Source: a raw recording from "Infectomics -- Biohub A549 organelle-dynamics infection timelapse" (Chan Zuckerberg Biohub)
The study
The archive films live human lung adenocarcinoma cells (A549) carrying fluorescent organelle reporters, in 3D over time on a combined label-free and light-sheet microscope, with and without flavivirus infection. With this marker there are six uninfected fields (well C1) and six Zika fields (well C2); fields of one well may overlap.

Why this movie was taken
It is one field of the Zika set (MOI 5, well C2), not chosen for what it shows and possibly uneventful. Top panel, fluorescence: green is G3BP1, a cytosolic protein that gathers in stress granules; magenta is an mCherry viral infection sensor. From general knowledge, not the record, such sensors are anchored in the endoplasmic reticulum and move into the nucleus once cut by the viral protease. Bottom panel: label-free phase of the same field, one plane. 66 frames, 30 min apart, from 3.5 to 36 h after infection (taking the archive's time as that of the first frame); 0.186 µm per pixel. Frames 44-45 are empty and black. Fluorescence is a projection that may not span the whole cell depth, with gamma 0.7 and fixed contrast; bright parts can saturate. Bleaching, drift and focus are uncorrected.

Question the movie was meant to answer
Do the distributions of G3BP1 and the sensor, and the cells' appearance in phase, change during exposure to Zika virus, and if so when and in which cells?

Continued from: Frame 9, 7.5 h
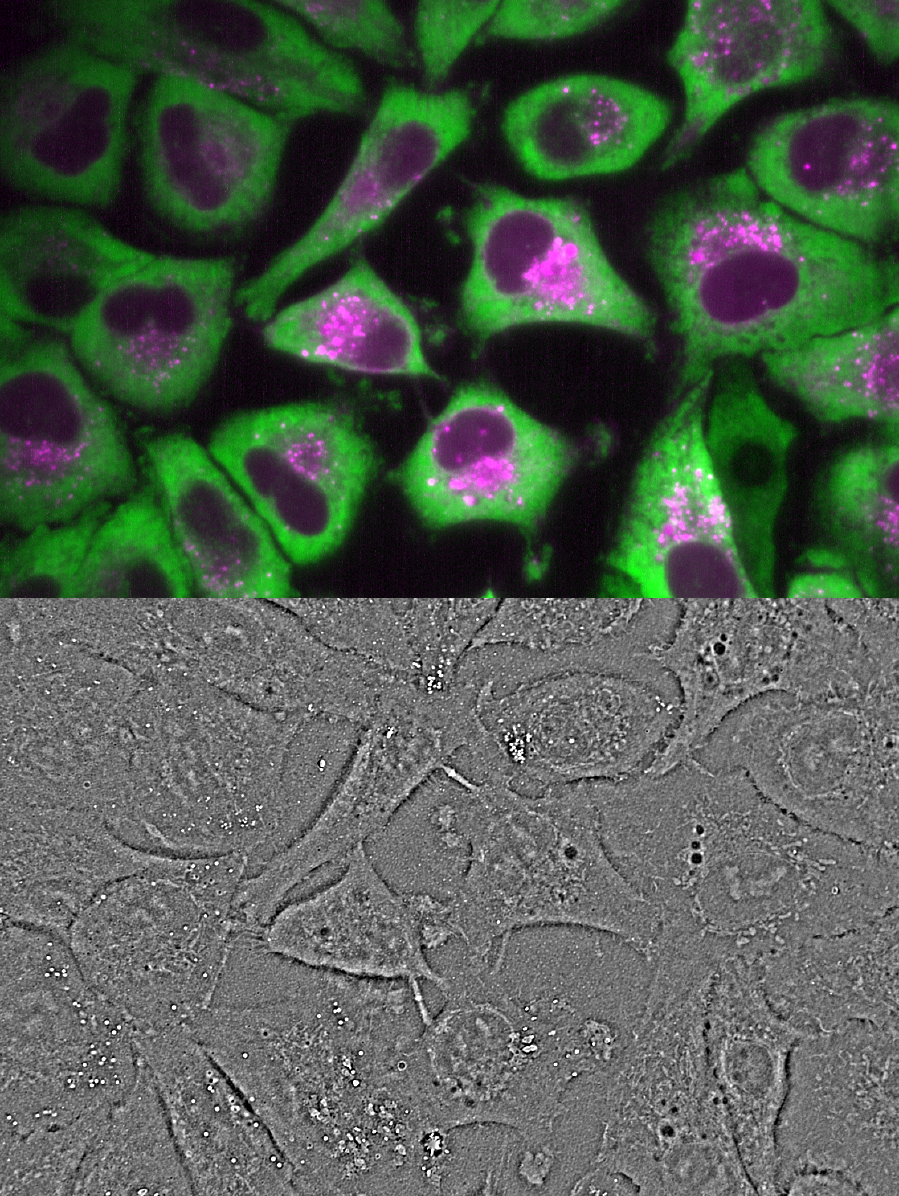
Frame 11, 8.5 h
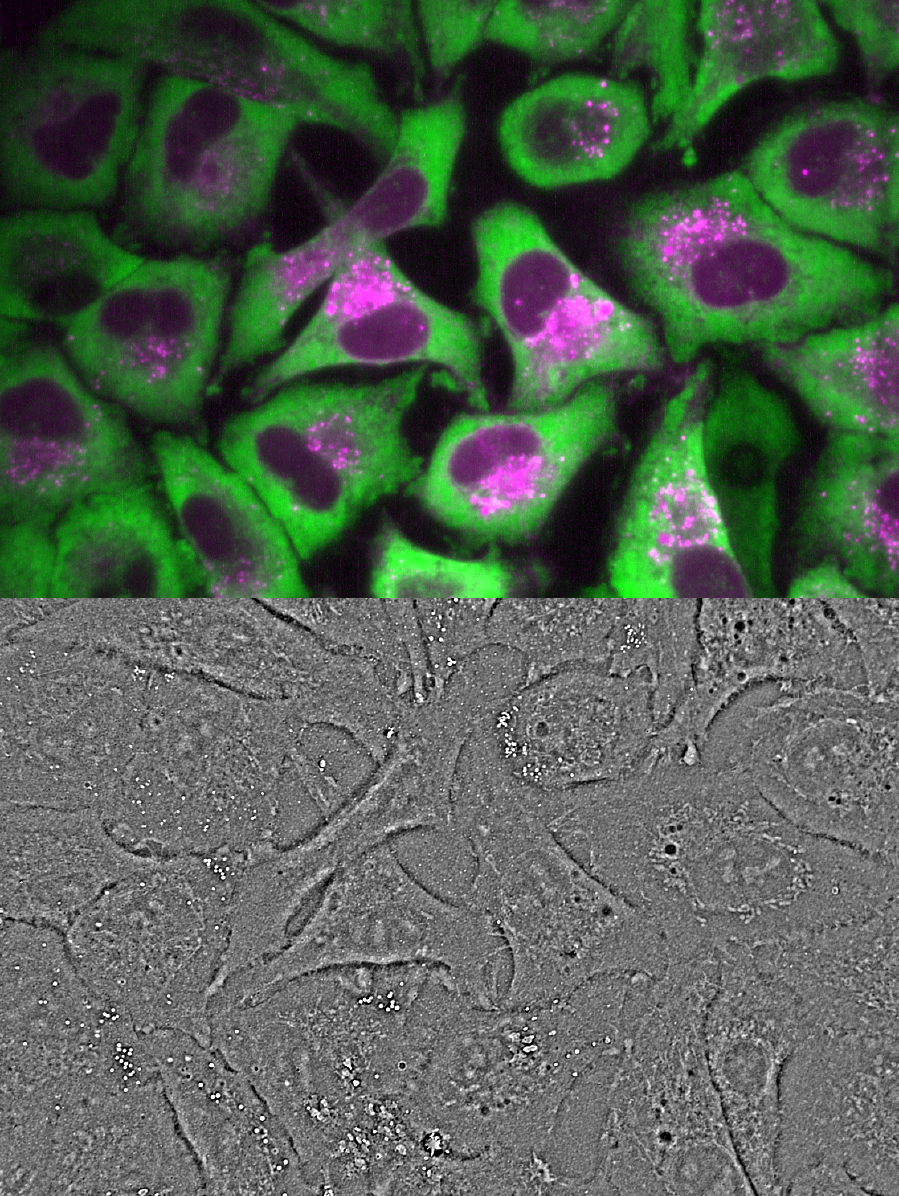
The four central daughters have most likely finished abscission: both bright rods between sisters were gone from phase by 8.0 h, before the cells moved substantially apart. Tension breakage of ordinary tethers could look the same, since no midbody remnant can be identified.

Freed, the daughters repolarise and spread. The elongated upper daughter now overlaps the triangular cell from the other division and has sent out a thin side process carrying sensor but little G3BP1. The triangular cell's sensor cluster has swung around its nucleus, probably as nucleus and centrosome reorient. The lower daughter has extended a broad G3BP1-filled protrusion toward the upper right-hand daughter. Several G3BP1 islands have vanished, fitting retraction of thin processes, although shed fragments could have been cleared or overrun.

A fine sensor rim outlines some daughter nuclei, consistent with ER-nuclear-envelope anchoring. Haze over the lower daughter's nucleus borders its vesicle cluster, so overlap remains likelier than cleavage. G3BP1 stays diffuse, without stress granules.

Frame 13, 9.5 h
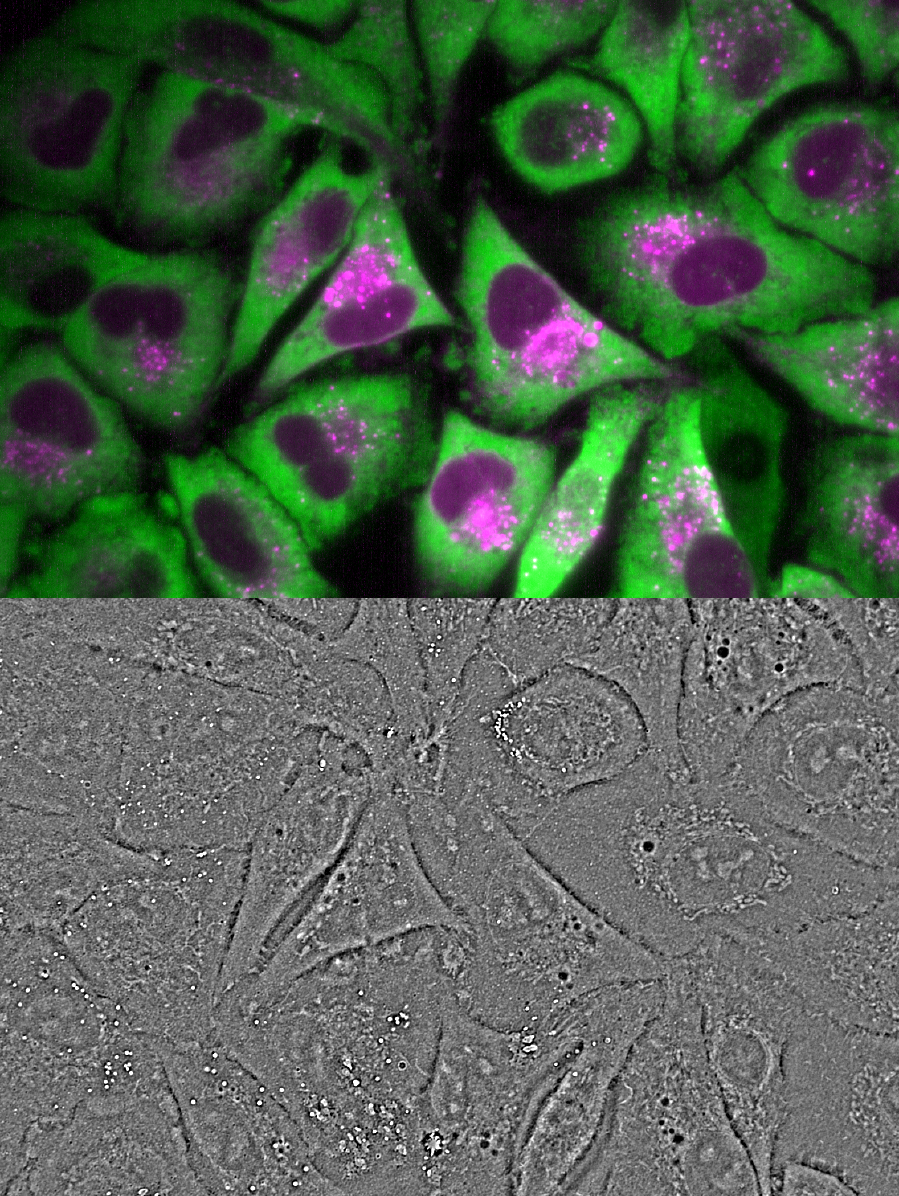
The cells are sorting out their positions after division. The elongated upper daughter has ended its overlap with the triangular cell: its nucleus and sensor cluster first shifted away while the opposite process stayed extended, then by 9.5 h that process had retracted. The two now lie side by side with a clear phase border. Nuclear movement before rear release is typical of actomyosin-driven migration.

A strongly G3BP1-expressing cell has entered from below and stretched into a narrow spindle. The lower daughter withdrew its protrusion as this newcomer advanced into the same space, which could be contact-induced retraction or simply a lost adhesion. G3BP1 is weakly excluded from the newcomer's nucleus, probably because cytosol lies above and below it in this narrow cell.

The upper right-hand daughter's sensor cluster includes conspicuous round vesicles, fitting enlarged endolysosomes. Several nuclei look faintly richer in diffuse sensor, but the change is too small to separate cleavage from focus or overlap. No stress granules are evident.

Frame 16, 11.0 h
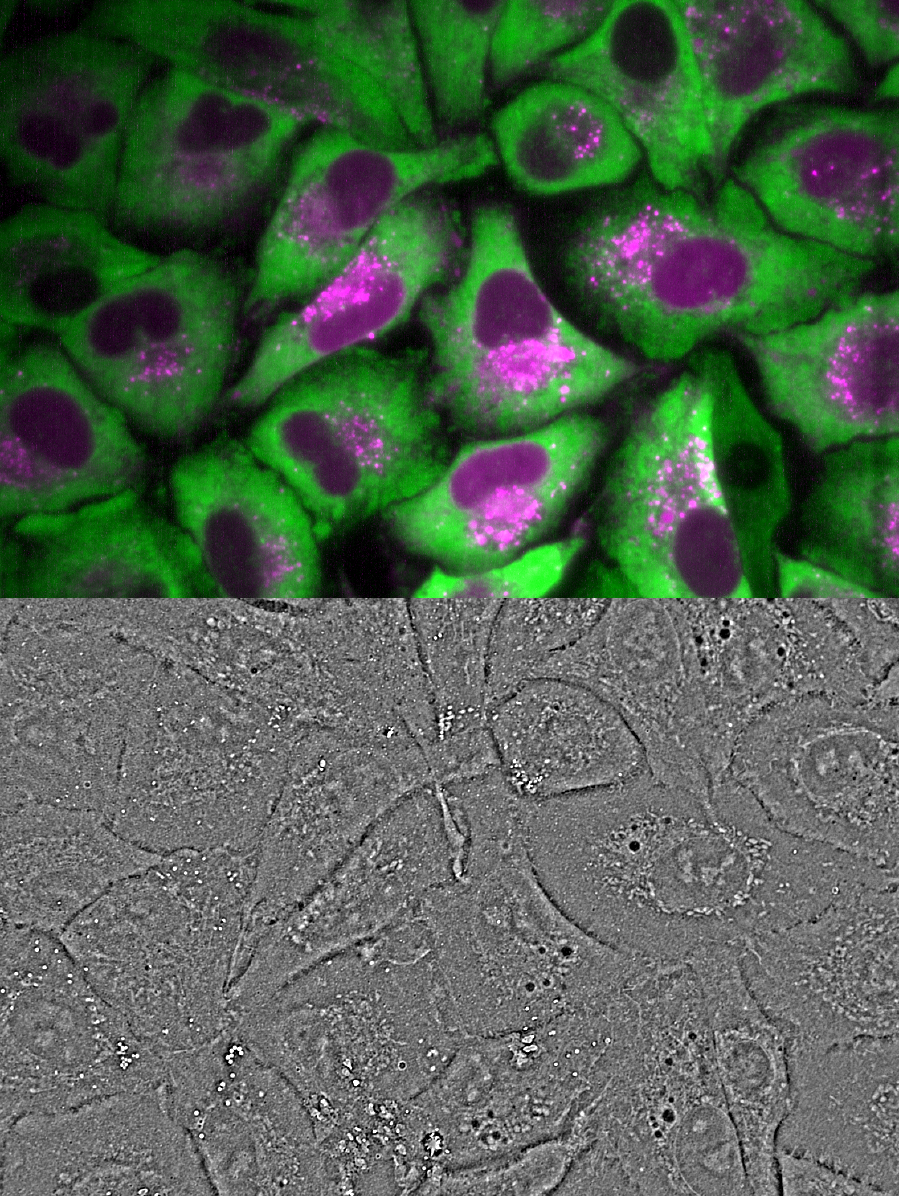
The lower daughter has taken back space its neighbour gave up. The newcomer reached farthest by 10.0 h, then pulled its body out by 10.5 h, leaving a long thin tail that had mostly retracted by 11.0 h. As it left, the lower daughter spread into the gap and its nucleus turned lengthwise. This strengthens contact-limited protrusion over chance adhesion loss as the cause of its earlier withdrawal.

The triangular cell has lost its corners and become an oblique spindle, with a bright strand left in phase, probably retraction fibres, near its old edge. The elongated daughter has widened and extended a process to the compact cell above.

Diffuse sensor now looks modestly stronger in several nuclei, including the lower daughter's, where it is even across the nucleus and so harder to blame on overlapping vesicles. Sensor-poor cells keep dark nuclei. Early protease cleavage is possible, but expression level or focus could explain this, so a sustained rise is needed. G3BP1 stays diffuse, without stress granules.

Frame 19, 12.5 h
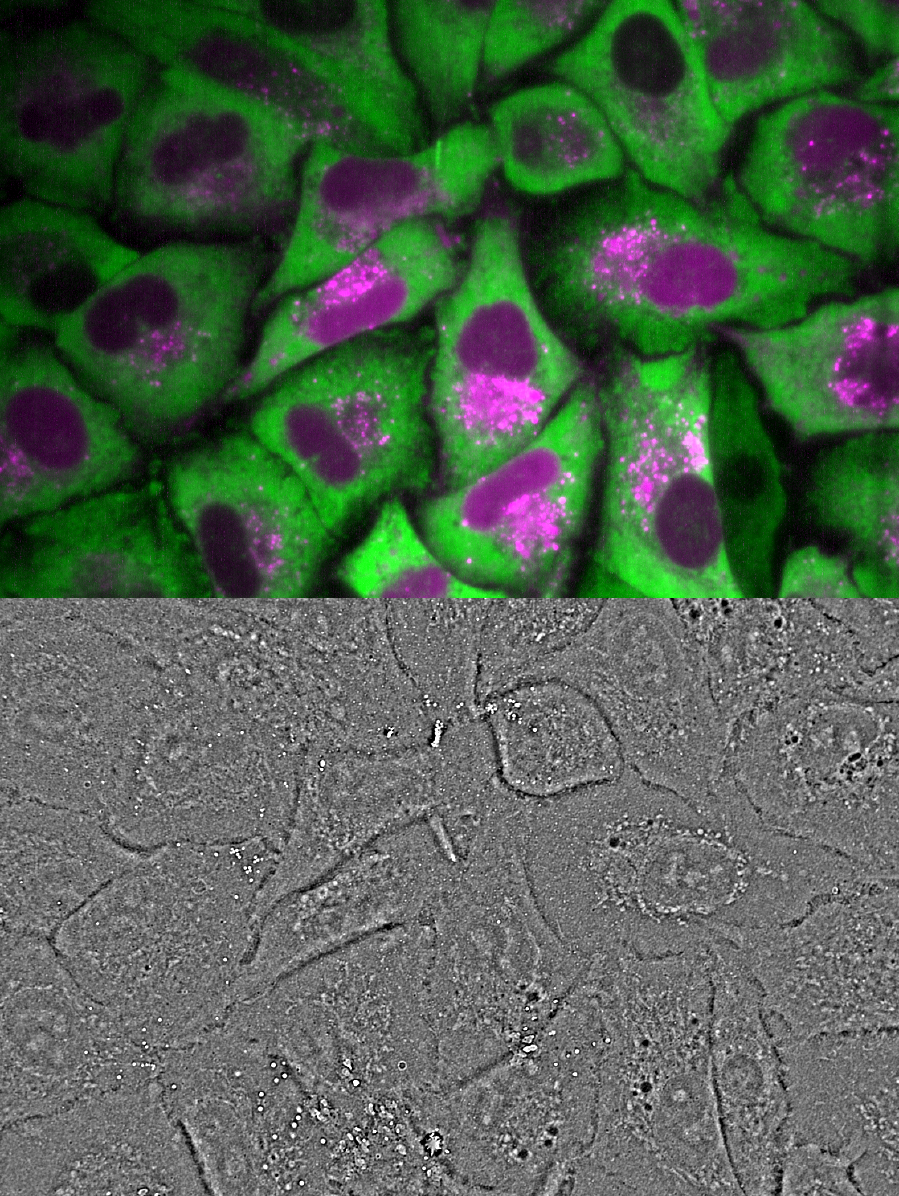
The central cells keep trading space, while sensor keeps climbing in some of their nuclei. The lower daughter swung its nucleus from nearly horizontal to steeply oblique by 12.0 h while pushing a pointed process up the flank of the upper right-hand daughter. That neighbour still held its side corner at 11.5 h, then withdrew it and narrowed, so contact may have prompted the retreat. On the lower daughter's other side, the strongly G3BP1-expressing newcomer drew back, shifted sideways and by 12.5 h wedged into the gap beside it, now showing its nucleus. Cells probably reach for space as their neighbours release it. The elongated daughter's nucleus has also turned, and its process has broadened against the compact cell.

Since 11.0 h diffuse nuclear sensor has risen by roughly a third in the lower daughter's oblique sister, the upper right-hand daughter and the large cell to their right, and slightly in the lower daughter itself. A vesicle-rich neighbour and the sensor-poor cells change much less. A sustained, selective rise favours protease cleavage over a focus or brightness change, although cell thickness could contribute. G3BP1 stays diffuse, without stress granules.

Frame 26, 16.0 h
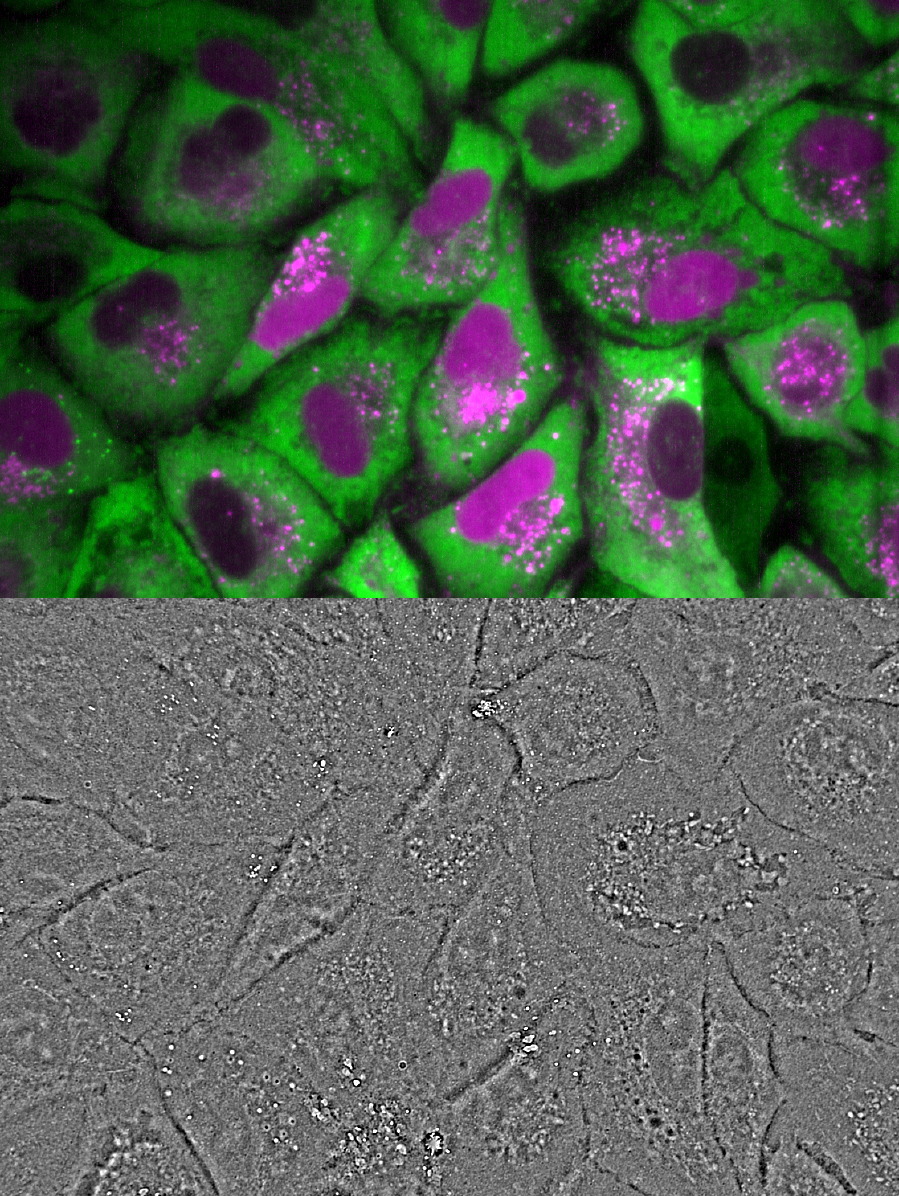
The sensor now gives persuasive evidence of viral protease activity. From 12.5 to 16.0 h sensor roughly doubles in the upper right-hand daughter's nucleus while its perinuclear cluster loosens, and it more than doubles in the elongated daughter. The lower daughter and the large cell gain about half as much again. Nearby vesicle-rich and sensor-poor cells keep dark nuclei, so a general brightness or focus change cannot explain this. In other work a similar ER-anchored reporter enters nuclei from about 8 h of dengue infection and rises steadily, with no rise in mock cells (PMC9640912). Cell thickening could contribute, especially in the elongated daughter, which has retracted its tail and compacted.

Cytoplasm is also responding. G3BP1 foci, probably stress granules, appear in a left-edge cell between 13.5 and 14.0 h and remain at 16.0 h, although its nucleus holds only modest sensor. In its lower-left neighbour, irregular G3BP1-poor gaps open by 15.5 h. In the large cell, sensor forms a patch beyond one nuclear end and phase granules coarsen; virus-driven ER remodelling could explain both cells. Another right-hand cell rounded by 13.0 h and left a small respreading cell, probably a daughter.

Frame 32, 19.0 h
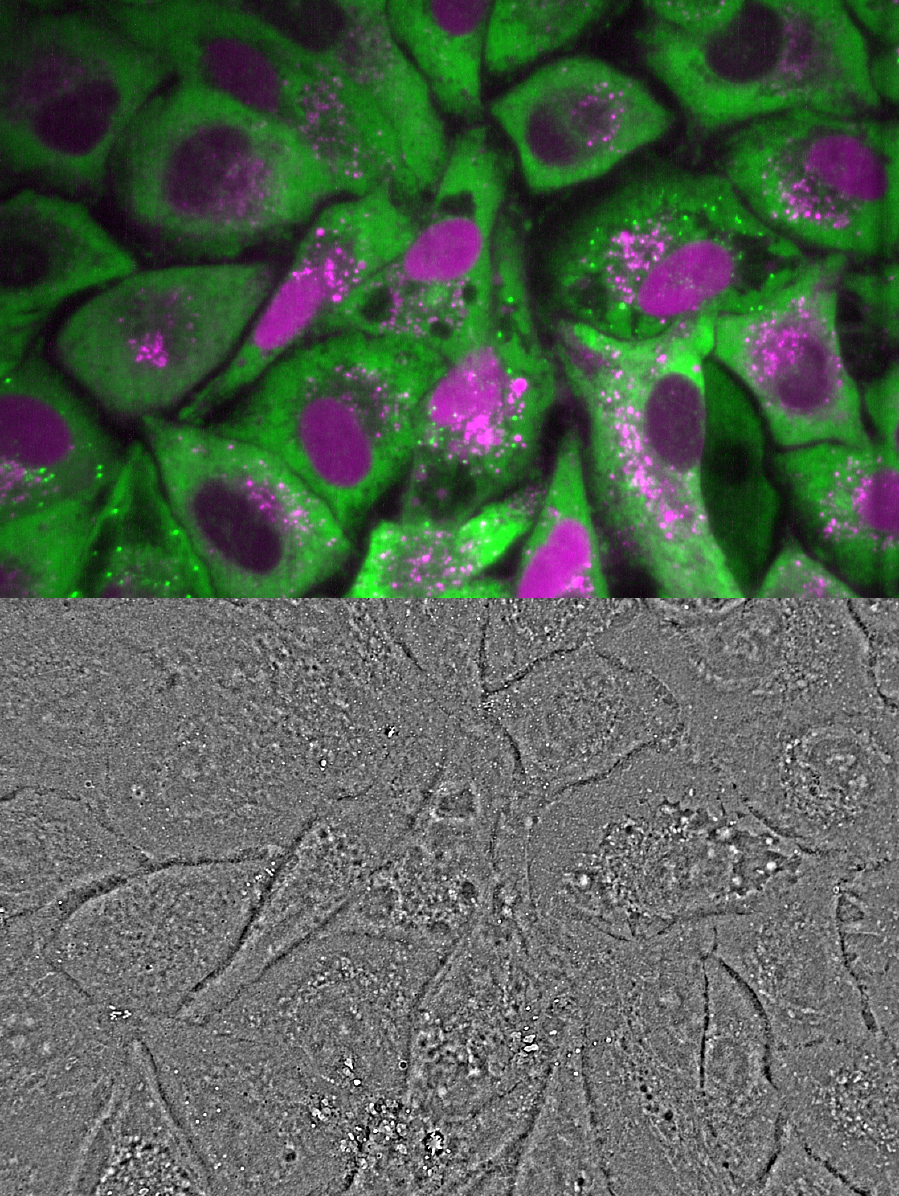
Infection now appears to be remodelling the cytoplasm of cells whose nuclei had already gained sensor. G3BP1-poor compartments like those already open in the lower-left cell spread around the large cell's nucleus by 16.5 h, and two central cells follow over the next hour. In these three cells nuclear sensor rose first, while several dark-nucleus neighbours keep intact cytoplasm, which strengthens the protease reading. The compartments are irregular, hold little sensor and have sharp phase borders. They are probably swollen ER, since Zika causes ER-derived vacuolation in other cells (PMC6971992), or dense viral membranes that exclude cytosol; endosomal vacuoles remain possible. The large cell's sensor patch at 16.0 h lay where one formed, favouring remodelling over vesicle gathering.

G3BP1 condenses in more cells. The lower-left cell gains foci from about 17.5 h, the lower central cell a few at 18.5 h, and the large cell many between 18.5 and 19.0 h as its compartments shrink. These are probably stress granules, fitting sudden translational arrest. The left-edge cell's foci have persisted since 14.0 h without such compartments, and the strongest sensor-positive nucleus, in the bottom cell, sits in cytoplasm without clear foci, so the responses are not tightly coupled.

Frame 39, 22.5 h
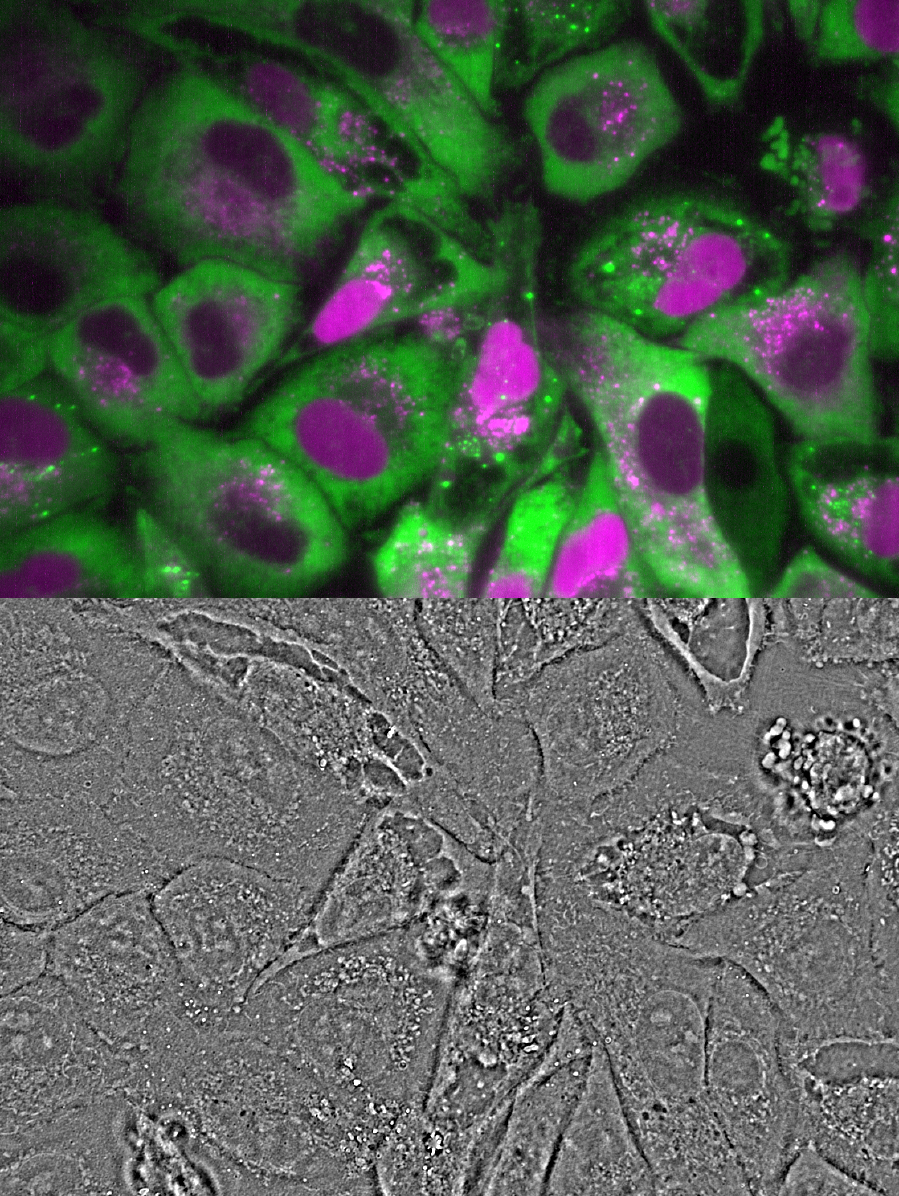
Infection has progressed from remodelling to collapse in several responding cells. The vacuolated central cell still had a sensor-filled but shrinking nucleus at 21.5 h. By 22.0 h it had collapsed into a small, coarse body in phase with only a remnant of its sensor, so it is probably dying, though loss of viability is not shown. The upper right-hand cell gained G3BP1 foci by 20.5 h without obvious large compartments, then between 22.0 and 22.5 h shrank into a blebbed body with fragmented G3BP1, as in apoptosis. A foci-bearing, vacuolated cell at the lower left had already collapsed by 21.5 h. Vacuolation and foci may therefore occur separately or together before collapse.

In the spindle cell beside the collapsed one, G3BP1-free compartments swell and merge around a strongly sensor-positive nucleus; an upper-left cell also vacuolates. Zika causes paraptosis-like death with ER-derived vacuoles in other cells (PMC6971992). The large cell's many fine foci become fewer and larger, probably by stress granule fusion. A sensor-poor cell meanwhile divides by 19.5 h and its daughters respread with dark nuclei, so general culture toxicity is unlikely.

